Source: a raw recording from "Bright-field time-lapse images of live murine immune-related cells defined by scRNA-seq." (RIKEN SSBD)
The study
The depositors filmed single live mouse cells, then isolated each with an automated cell picker and profiled it by single-cell RNA sequencing, which gave its type. One set covers three cell lines (T cell, leukemia, hematopoietic progenitor), apparently imaged as a mixture (inferred from the file name); the other covers primary CD4+ T, CD8+ T and B cells from blood.

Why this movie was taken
It is one of many recordings that pair a cell's label-free appearance with its sequencing-defined type; it was not chosen for any event. This cell was assigned to the T cell line. Greyscale bright field, Nikon Ti2-E inverted microscope, 20x objective, one focal plane; brightness is optical contrast and depends on focus, not a reporter. No treatment or control is recorded; medium, temperature and substrate are unknown. 30 frames, 1 min apart, 0 to 29 min. The field is a 32 x 32 µm crop, enlarged 4x (0.08 µm per pixel as shown), with fixed contrast. The crop appears re-centred on the cell in each frame (inferred), so travel across the dish cannot be read.

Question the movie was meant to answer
What do the outline, size and internal texture of this cell look like over 29 min, and do they change?

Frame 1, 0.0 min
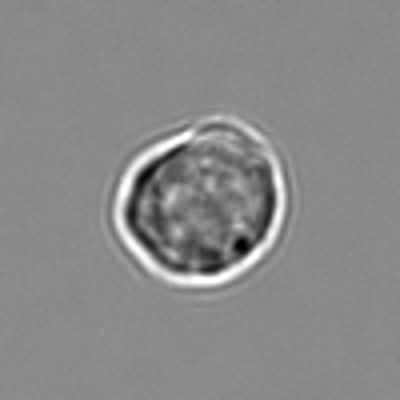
This is a single mouse cell of a T cell line. In T cells generally, a large nucleus fills most of the volume, leaving a thin layer of cytoplasm for mitochondria, lysosomes and lipid droplets. Beneath the membrane, a cortex of actin and myosin II holds the cell round under tension. Where actin polymerises against the membrane, the cell pushes out a ruffle or lamellipodium; where the membrane detaches from the cortex, internal pressure inflates a bleb. Nothing is added here: the recording follows unprovoked behaviour over 29 min, asking whether outline, size and texture hold steady before the cell is picked for sequencing.

The cell now looks intact, about 13 µm across, large for a resting lymphocyte but plausible for a cycling line. A sharp refractile boundary around most of it suggests an intact membrane and a rounded, weakly spread body. It is not symmetrical, though: one side carries a shallow cap, roughly 6 µm wide, with a thin edge and faint streaks beneath. This is probably a bleb or a broad actin-driven protrusion; one frame cannot say which. The mottled interior shows no clear nuclear border. A compact dark body about 1 µm wide near the opposite margin could be a lipid droplet or lysosome, and offers a landmark for internal movement.

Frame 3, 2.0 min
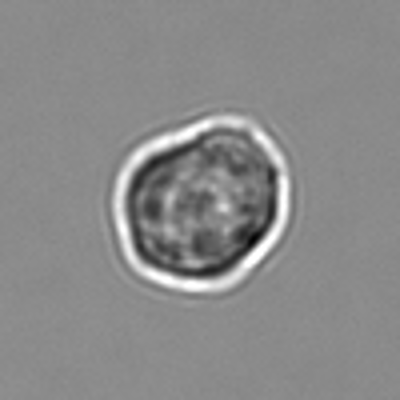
The cell is remodelling its edge within minutes, and the cap is being absorbed into the main body rather than pinching off. At 1 min the cap has broadened, mottled cytoplasm fills the space beneath its edge, and a notch marks one shoulder. By 2 min the notch has relaxed to a shallow dip and the cap carries nearly the same thick refractile boundary as the rest of the cell. In blebs of other cells, growth stops after about 10-30 s and an actin cortex then reforms under the membrane (PMC4632591), so a rebuilt cortex is one plausible reading. A thin actin-driven ruffle that thickened as cytoplasm flowed in would look similar, and a small focus shift may add to the thicker rim.

Projected area grows by about 7-8%, mostly in the first minute and on several sides. Slight flattening or a focus change could cause this without volume gain. The outline is also more angular, probably because cortical tension is uneven. The compact dark body merges with the dark margin by 1 min, beside a flattening stretch of edge, so it is no longer a reliable landmark.

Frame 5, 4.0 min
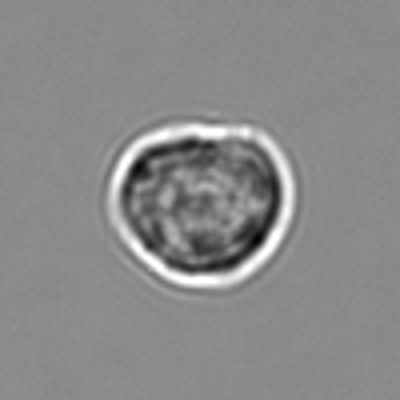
The cell finishes taking in the cap, and its whole outline adjusts as it does so. At 3 min the dip beside the cap sharpens again, so the relaxation noted at 2 min was not steady. By 4 min the cap's crest has levelled into a nearly flat edge with a small kink, while the cell has shortened by about 1 µm along that axis and widened slightly across it. Projected area hardly changes, which suggests cytoplasm was redistributed rather than lost. Actomyosin contraction drawing the cap inward is the likely cause; a slight tilt of the cell could contribute.

Inside, a dark body roughly 1 µm wide appears to shift 2 µm along the periphery by 3 min, then reaches the margin by 4 min. Dark patches on the opposite side stay put, arguing against simple rotation of the whole cell. Local cytoplasmic flow or motor-driven transport could move such an organelle, but at one frame per minute its identity is not certain.

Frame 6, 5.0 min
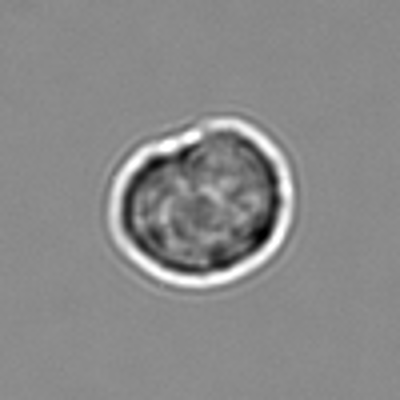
The cell is pushing out again on the side where the cap sat, so my 4-min statement that it had finished taking the cap in was premature. The flat crest has split into two behaviours: one half has drawn inward by about 0.7 µm, while the half beside it has risen by about 0.8 µm into a rounded lobe several micrometres across. The refractile boundary breaks where they meet, probably because the membrane there is thin or steeply folded.

Projected area changes little, so contraction of one cortical stretch probably drives cytoplasm toward a weaker neighbour. The near-equal inward and outward movements fit that exchange. The lobe's interior is smoother than the mottled body, as expected if organelles have not yet entered. A bleb fits this smooth, rounded form, but an actin-driven protrusion remains possible.

The peripheral dark body seen at 4 min is no longer distinct; it may have moved along the indented edge or left focus. Dark patches on the far side largely keep their places, so the remodelling remains mostly local.

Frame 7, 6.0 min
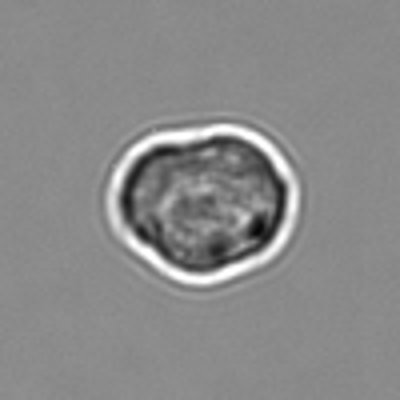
The cell is reabsorbing the lobe it pushed out a minute ago, and its remodelling is no longer mostly local. The lobe's crest has dropped by about 0.5 µm, the indented stretch beside it has moved back out by a similar amount, and a nearly continuous refractile boundary now bridges the break. Mottled texture reaches beneath the crest, so cytoplasm has probably filled the lobe. A bleb regaining its cortex fits this timing, as blebs in other cells often retract within a minute or two, but a collapsing ruffle is not excluded.

Meanwhile the opposite side, smoothly convex before, gains two shallow dips flanking a blunt bulge. The cell shortens along the lobe's axis and widens across it by somewhat under 1 µm each, with little change in area, suggesting that cortical contraction is redistributing cytoplasm.

A dark body just over 1 µm wide now stands clear of the margin; it has barely moved, so the edge mainly shifted outward around it.

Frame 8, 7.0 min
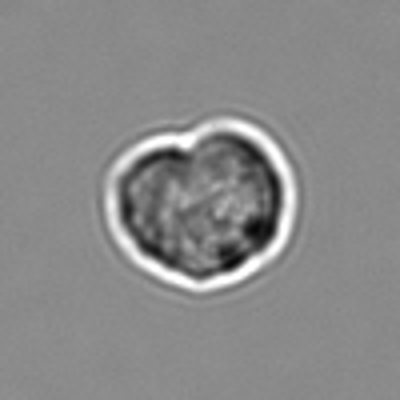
The cell is pushing the lobe out again, so the reabsorption at 6 min was only a brief pause. The crest rises about 0.5 µm, and the dip beside it tightens into a sharp notch where the refractile rim thickens. A contracted cortical band is probably holding the membrane at the notch while cytoplasm is driven into the weaker stretch next to it. Repeated swelling at one site suggests a persistently weak cortex there, although an actin-driven protrusion would also fit. The notch is one-sided, which argues against a division furrow.

Opposite the lobe, the two dips become shallower and the blunt bulge sharpens into a point, probably under local cortical tension. The cell regains about 1 µm along the lobe axis and narrows only slightly, so its projected area rises by about 5%, through slight flattening or a focus change.

The interior is also rearranged: a faint oblique dark line a few micrometres long appears centrally, possibly a nuclear or membrane fold. The larger dark body and the margin beside it hardly move, but the body broadens until it meets the dark margin, probably because focus changed or another granule came into view.

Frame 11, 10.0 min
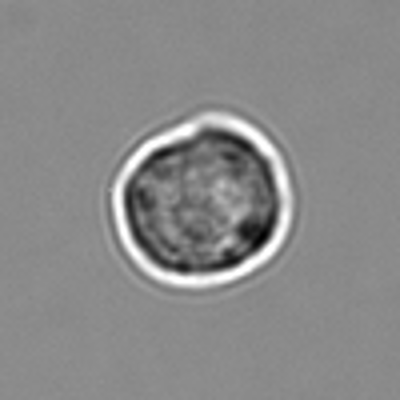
The cell is rounding up: its cortex now seems to pull more evenly, and the lobe merges into the body instead of being pinched off. The notch beside it opens into a step by 8 min and is almost gone at 9 min, as expected if the contracted band there relaxed. A low shoulder returns at 10 min, so this site remains prone to deform, though less than before.

The opposite side smooths later. Its point persists at 8 min, flattens at 9 min around a small, bright pucker, probably a brief membrane fold, and becomes evenly convex by 10 min. The cell narrows by somewhat under 1 µm across the lobe axis while its length hardly changes; slight tilt or cytoplasm moving out of the focal plane could explain this without volume loss.

The larger dark body stays near the same margin throughout, again arguing against whole-cell rotation. Its smaller neighbour stands clear at 8 min, then fades toward the edge. The oblique central line is gone by 8 min, so it was a transient fold or focus effect rather than a lasting nuclear feature.

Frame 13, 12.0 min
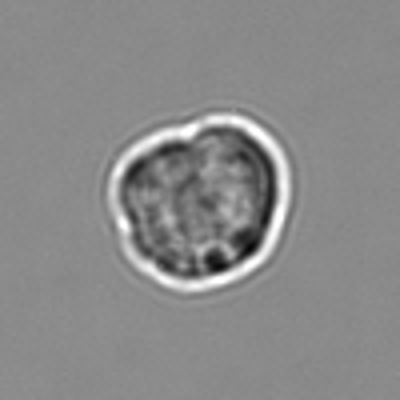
The cell briefly evens out its outline, then folds in again at the old site, so the rounding noted at 10 min did not last. At 11 min several small facets replace the shoulder. By 12 min a notch returns beside a low, broad lobe, and two kinks on another flank bracket a stretch about 4 µm long with a fainter rim. Overall size barely changes, so uneven cortical contraction is probably reshaping the cell without much volume loss. The recurring notch supports a persistent local difference in cortical strength.

The larger dark body shifts about 1 µm one way along the margin by 11 min, then about 2 µm back by 12 min. Its smaller neighbour moves clear of the edge, then also shifts in the return direction. Central texture changes at 11 min and partly recovers, so the cell may have rocked or tilted; this weakens my earlier case against rotation and could partly explain the vanishing shoulder. The neighbour is now a distinct, haloed granule, perhaps a lipid droplet or lysosome brought into better focus.

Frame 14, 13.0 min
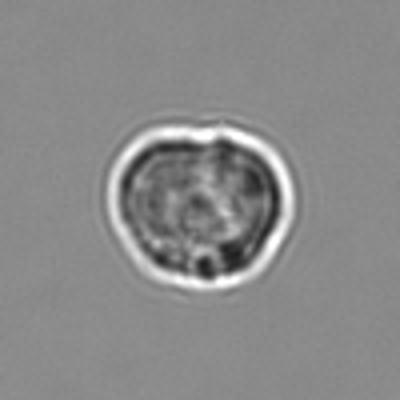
The cell's outer layer has probably turned slightly in the plane of view while its cortex drew in the lobe. The haloed granule and the larger dark body beside it shift about 1 and 2 µm the same way around the periphery. The notch and a dark patch just inside the opposite edge follow in the same rotational sense, all by very roughly 10-20°. This shared motion fits a common cause better than separate organelle transport, so my earlier case against rotation does not hold for the periphery in this interval. The mottling nearer the centre hardly turns, however. Peripheral cytoplasm and cortex sliding past the nucleus would fit better than the whole cell turning rigidly, although rolling could look similar. Because the notch appears to travel with the organelles, it probably marks a place on the cell's own cortex.

Meanwhile the notch opens into a shallow dip, the lobe loses its crest, and the two kinks on the flank smooth out. The cell shortens by about 1 µm along the lobe axis and widens by only about 0.3 µm, yet its projected area falls by no more than about 2%. Filling of the flattened flanks therefore accounts for most of the shortening, with no need for volume loss.

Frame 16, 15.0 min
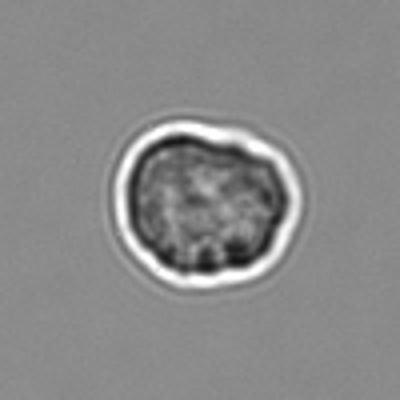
The cell smooths out the old notch, then folds inward over a broader stretch of the same side, without clear further rotation. At 14 min the notch has opened into a gently sloping edge; by 15 min a wide, shallow concavity lies about 2 µm along the periphery from its former position, and the neighbouring flank bulges to a blunt point above a slight dip. Overall dimensions barely change, so uneven cortical contraction probably shifts cytoplasm into the adjoining flank.

The haloed granule presses against the margin beside a small indentation at 14 min, then stands out again at 15 min. It, the larger dark body and a central dark spot end within roughly 0.5 µm of their 13-min positions. The fold therefore shifted relative to the organelles, which weakens my 13-min suggestion that it marks a fixed place on the cortex. Contraction spreading along the cortex, or an old fold relaxing while a new one formed, could explain this. The heavier rim may partly reflect focus.

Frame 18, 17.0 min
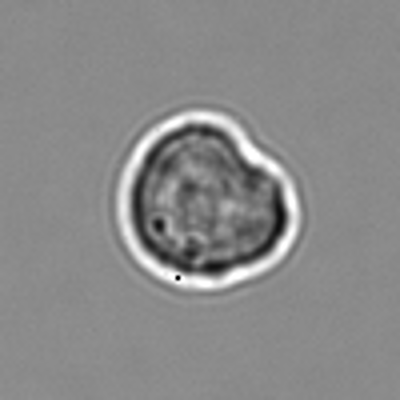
The cell pushes out a broad lobe beside the fold while its outer layer turns by roughly 20-30°. At 16 min the concavity deepens into a sharp notch, and the flank beside it swells into a rounded cap. A smooth layer about 1-2 µm thick lies between the cap's edge and a darker arc inside. Membrane lifted off an older cortex would look like this, so a bleb is plausible, but a focus change could also produce such arcs.

By 17 min the cap stands higher, lengthening the cell by about 1 µm. The notch has opened into a wider dip as the shoulder across it draws in, probably by local contraction.

Three dark bodies on the opposite side shift the same way around the periphery, as does the dip, which travels about 3 µm. This revives the 13-min idea that the fold travels with the outer layer, although the dip also changes shape. The central mottling turns by only about 10°, so the periphery is probably sliding past the nucleus, or the cell is rolling, rather than turning rigidly. One body now stands clear of the margin with a sharp halo, probably a droplet or lysosome better in focus.

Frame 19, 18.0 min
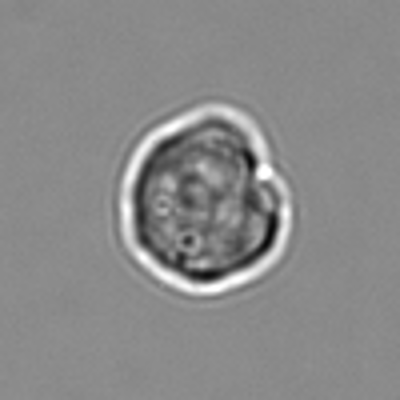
The cell is pinching its fold into a tight cleft and probably turning slightly again. The wide dip of 17 min has closed to a narrow notch with a very bright point at its mouth, where steeply folded membrane would focus light. Contraction of the cortex could draw the two shoulders together, but rotation or tilt may also show the fold more edge-on. The cap narrows to a blunt crest as the cell lengthens by about 1 µm and slims by a similar amount across, so cytoplasm is probably being redistributed rather than lost.

Just beyond the cleft, the shoulder now has a thin-edged pocket 2-3 µm wide, with a pale crescent outside a darker inner band. A small new bleb would fit, as would overlapping folds.

The cleft and the dark bodies appear to shift the same way around the periphery, by roughly 5-20°. One body now seems pale-centred while another gains a sharp halo; this suggests changes in depth and makes their identities uncertain.

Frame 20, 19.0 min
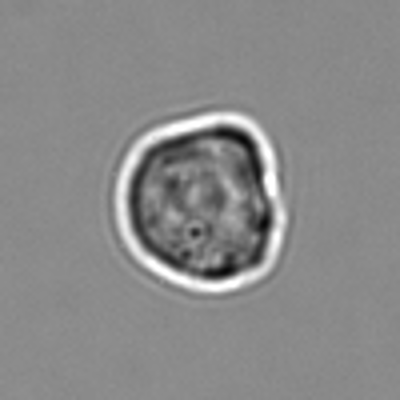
The cell is relaxing its cleft and drawing the cap back in. The tight notch has opened into a shallow dip, the bright point at its mouth has spread into a streak along the edge, and the cap's narrow crest has flattened into a sloping shoulder. The cell shortens by somewhat under 1 µm with almost no change in width. Loosening of a contracted cortical band at the cleft, with tension returning over the cap, would explain both. A focus change probably contributes, since the refractile rim is heavier around the cap.

The pocket beyond the cleft has lost its clear crescent, leaving a pale sliver beside a dark patch. A refilled bleb or an unfolding membrane could each look like this.

The haloed body moves just under 1 µm, mainly inward from the margin, and its neighbour shifts slightly. Their motion around the periphery is opposite in sense to the cleft's, so simple rotation does not explain this interval. The pale-centred body is no longer distinct, probably because it left focus.

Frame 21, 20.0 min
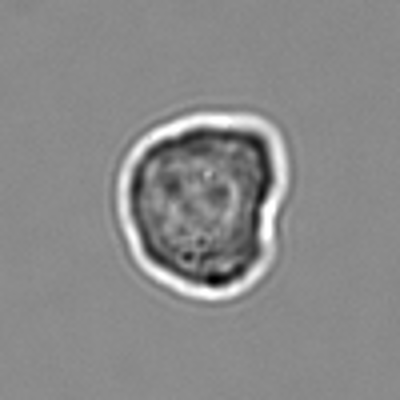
The cell moves its fold along its edge: the pocketed shoulder beyond the cleft collapses while the cap's flank swells. The shoulder draws inward by just over 1 µm, its dark patch disappears, and a broad, brightly rimmed concavity replaces it. The flank moves out by roughly 1 µm into a blunt corner, so the cap's withdrawal at 19 min was only a partial retreat. Overall dimensions barely change, so contraction under the shoulder probably drove cytoplasm into the neighbouring, weaker cortex.

The fold shifts about 2-3 µm, while the two dark patches in the cell's middle stay within about 0.5 µm and the haloed body moves slightly in the opposite rotational sense. Here the fold therefore changes place relative to the contents, which favours spreading contraction over whole-cell rotation, though tilt remains possible.

The haloed body shifts just under 1 µm toward the margin and loses contrast as its neighbour, almost stationary, sharpens. Opposite changes in contrast suggest that the two moved in depth differently, so a uniform focus shift is not enough.

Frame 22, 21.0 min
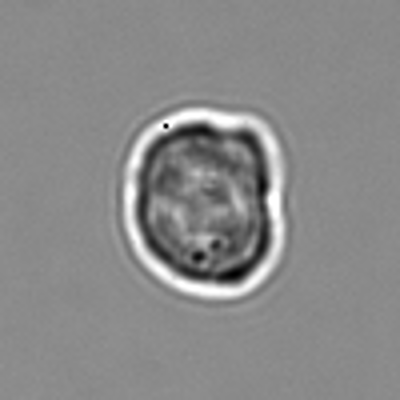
The cell refills the concavity and begins a second fold on the far side of the adjoining flank. The shoulder below the concavity moves out by about 0.7 µm, leaving a tight notch. Across it, the blunt corner draws in by a similar amount, and a shallow dip now separates it from the neighbouring edge. The cell narrows by somewhat under 1 µm and lengthens by only 0.2-0.3 µm, with no change in projected area, so contraction has probably shifted to the flank and pushed cytoplasm elsewhere without much volume loss.

Both dark bodies inside the margin and the dark patch at the edge move roughly 0.6-1.3 µm the same way around the periphery, and the notch follows, opposite to the sense in which the fold had been travelling. A turn of about 10-20° fits these landmarks, unlike at 20 min, but the central dark patches do not clearly join in. Peripheral cytoplasm sliding past the nucleus, or tilt, is therefore also possible. The tiny black point on the bright rim is probably a saturated-pixel artefact, not a granule.

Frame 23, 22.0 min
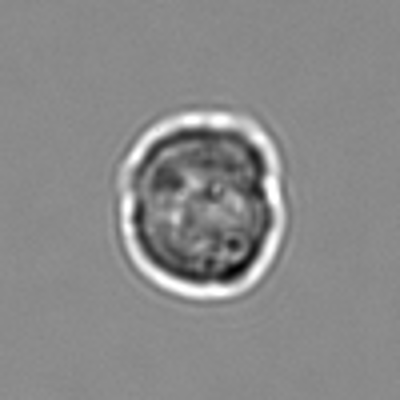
The cell takes back its newest fold while the older notch persists and the rim weakens briefly on the opposite flank. The second dip has flattened into a nearly smooth crest, so it was short-lived. The neighbouring shoulder has rounded inward by roughly 0.5 µm, and the notch has widened into a dark wedge with a blunt point beyond it. Across the cell, the refractile rim fades over about 2 µm and the edge bulges by no more than 0.2-0.3 µm, close to the limit of resolution. Membrane lifting off weak cortex as a small bleb would fit, but a ruffle or tilt could look similar. Overall size barely changes, so cytoplasm is probably being redistributed again.

The two dark bodies appear to shift another 1-1.5 µm around the periphery, and the notch follows in the same sense, but the central patches stay put. That again favours the peripheral layer sliding past the nucleus, or tilt, over rigid rotation. The body nearer the margin fades while its neighbour gains a sharp halo, probably from a change in depth, although an exchange of places between frames cannot be excluded.

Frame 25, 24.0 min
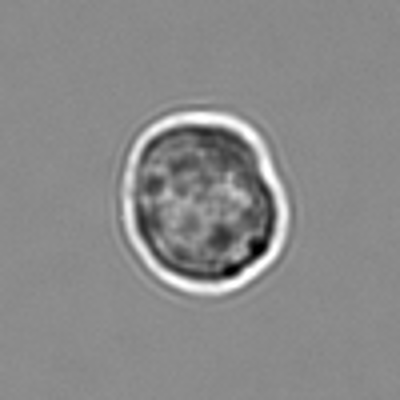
The cell regains an even rim on the flank that faded at 22 min within a minute, and the old notch loosens into a broad, shallow waist. At 23 min, the flank above the notch straightens from a blunt corner to a point. By 24 min, that corner has rounded off, and the fold lies roughly 1.5 µm further along the edge, above a fuller shoulder. Overall size barely changes, so contraction has probably spread along the cortex, shifting cytoplasm into the shoulder.

The haloed body and its marginal neighbour move about 1-1.5 µm the same way around the periphery by 23 min, then hardly turn further. The fold moves in the same sense by a similar total, but steadily over both minutes. The fold and the peripheral contents therefore seem loosely coupled, as a cortex dragging the cytoplasm beneath it might do, rather than rigidly joined. The haloed body ends as a dark mass against the margin, with its neighbour across a slight flattening of the edge. They have probably been squeezed toward the cortex, although the coarser, softer texture at 24 min suggests that focus or tilt also changed.

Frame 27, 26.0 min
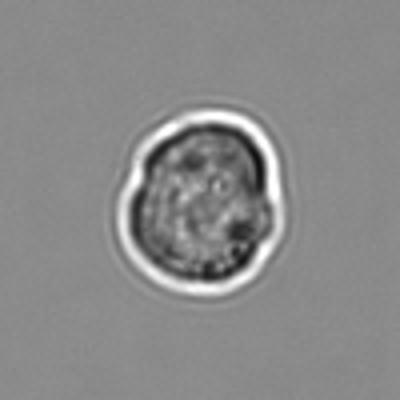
The cell releases its old waist and folds in on the opposite flank, so contraction has probably shifted to a different stretch of cortex. At 25 min the waist briefly sharpens and the cell end above it becomes blunt-pointed. By 26 min that end has rounded and the waist has filled outward by roughly 0.5 µm, while a new notch dents the far flank above a fuller bulge. Because one indentation relaxes as the other appears, this does not look like a division furrow closing from both sides.

The shoulder below the old waist shrinks to a bump 3-4 µm wide with a pale interior and little dark inner rim. A small bleb would fit, but the edges beside it also changed, so overlap or tilt could expose it.

The marginal dark bodies slide 1-2 µm around the periphery and now resolve into several small granules, probably partly through focus. A deeper dark patch shifts over 1 µm the opposite way, toward the bump, arguing against rigid in-plane rotation. Internal flow or rolling could explain this.

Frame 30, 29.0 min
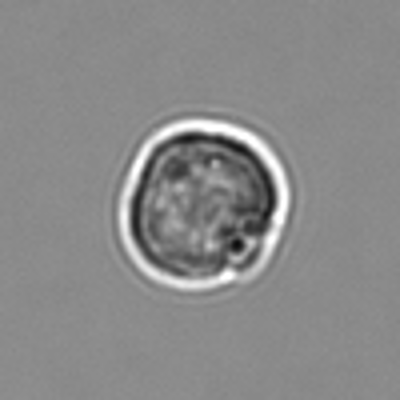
The cell evens out its far flank and moves its deformation back to the side holding the granules. The notch noted at 26 min fills out by 27 min, leaves a slight dip at 28 min and is nearly gone by 29 min. The bump opposite broadens to a blunt point, merges into a rounded upper flank, and a dip forms below it. By 29 min a thin-rimmed pocket about 4 µm wide fills that dip, with a bright fold at one end. A bleb pushed out through weak cortex would fit, as would overlapping folds.

The cell shortens by about 1 µm with little change in width, probably through tilt or rounding out of plane. The large dark patch shrinks as a neighbouring granule becomes sharply haloed, probably by changing depth, and no shared rotation is evident.

Over 29 min, the cell stays near 13-15 µm across, remodelling its outline almost every minute without visible division or rupture. Its changing texture partly reflects focus.

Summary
This T-cell-line cell behaves like a pressurised body under an actomyosin cortex: where the cortex contracts, the edge folds inward, and cytoplasm probably swells the weaker cortex nearby. A thin-edged cap at 0 min is absorbed by about 4 min. A lobe then rises, sinks and rises again beside a notch, clearest at 7 min. The outline is smoothest at 11 min, but the notch returns at 12 min. From then until 20 min the fold travels one way around the edge, by about 115° at roughly 1.3 µm per minute, deepening into a cleft at 18 min. It then drifts back about 30° by 24 min and is nearly gone by 27 min. A new notch appears on the opposite flank at 26 min and fades by 29 min, when a thin-rimmed pocket lies beside the granules.

The contractile mechanism is inferred; no actin or myosin was labelled. Bleb, ruffle and overlapping fold cannot be reliably separated. Some changes fit turning or tilt, but edge, granules and centre often moved differently. No division or rupture is visible.

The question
The movie answers this partly. Outline is answered clearly: it changes almost every minute, but around one long-lived fold, from capped (0 min) to notched and lobed (7 min), nearly even (11 min), cleft (18 min), elongated (21 min) and nearly round with a pocket (29 min). Projected size stays fairly steady: outer height and width stay about 13-15 µm, and area varies by about 3% (standard deviation), without a lasting trend before a slight fall at the end. Shortening along one axis is often, but not always, matched by widening across it. Volume cannot be measured in one plane. Internal texture is answered only in part: it is mottled throughout, with dark granules near one margin, but its details change with focus and depth, as at 21 and 29 min. No clear nuclear border is visible. One cell cannot show what is typical of its type.

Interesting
1. One fold persists and then travels. The narrowest side stays near one place until 12 min, moves steadily until 20 min, then partly returns. In other cells, blebs grow within tens of seconds (PMC9337749) and retract in 1-2 min (PMC4632591), so a single bleb does not explain it; a travelling band of cortical contraction could. In three other recordings of this line, the narrowest side jumped by more than 30° in about half to three-quarters of the one-minute steps, against one step in 29 here. I am confident of the travel, unsure of the cause. Imaging F-actin, myosin II and membrane together, with and without a myosin inhibitor, would test it.

2. Dark granules lie near one margin in many frames, and a pocket opens beside them at 29 min. In cytotoxic T cells that recognise a target, lysosome-related granules gather around the centrosome (PMC4448150); whether this unstimulated cell does the same is a guess. I am moderately sure of the clustering, but identity is unknown and the link to the pocket rests on one episode. Lysosome, lipid-droplet and centrosome dyes would test it.

3. Peripheral granules turn with the fold at 12-18 min, by about 40° against the fold's 75°, and both reverse at 20-24 min, while the central mottling shows no matching steady turn. At 18-20 min granules and fold move oppositely. Cortex loosely dragging cytoplasm past the nucleus would fit. Confidence is moderate for the motion and low for the cause, because rolling or tilt could mimic it. Fast three-dimensional imaging with nuclear and membrane labels would decide.

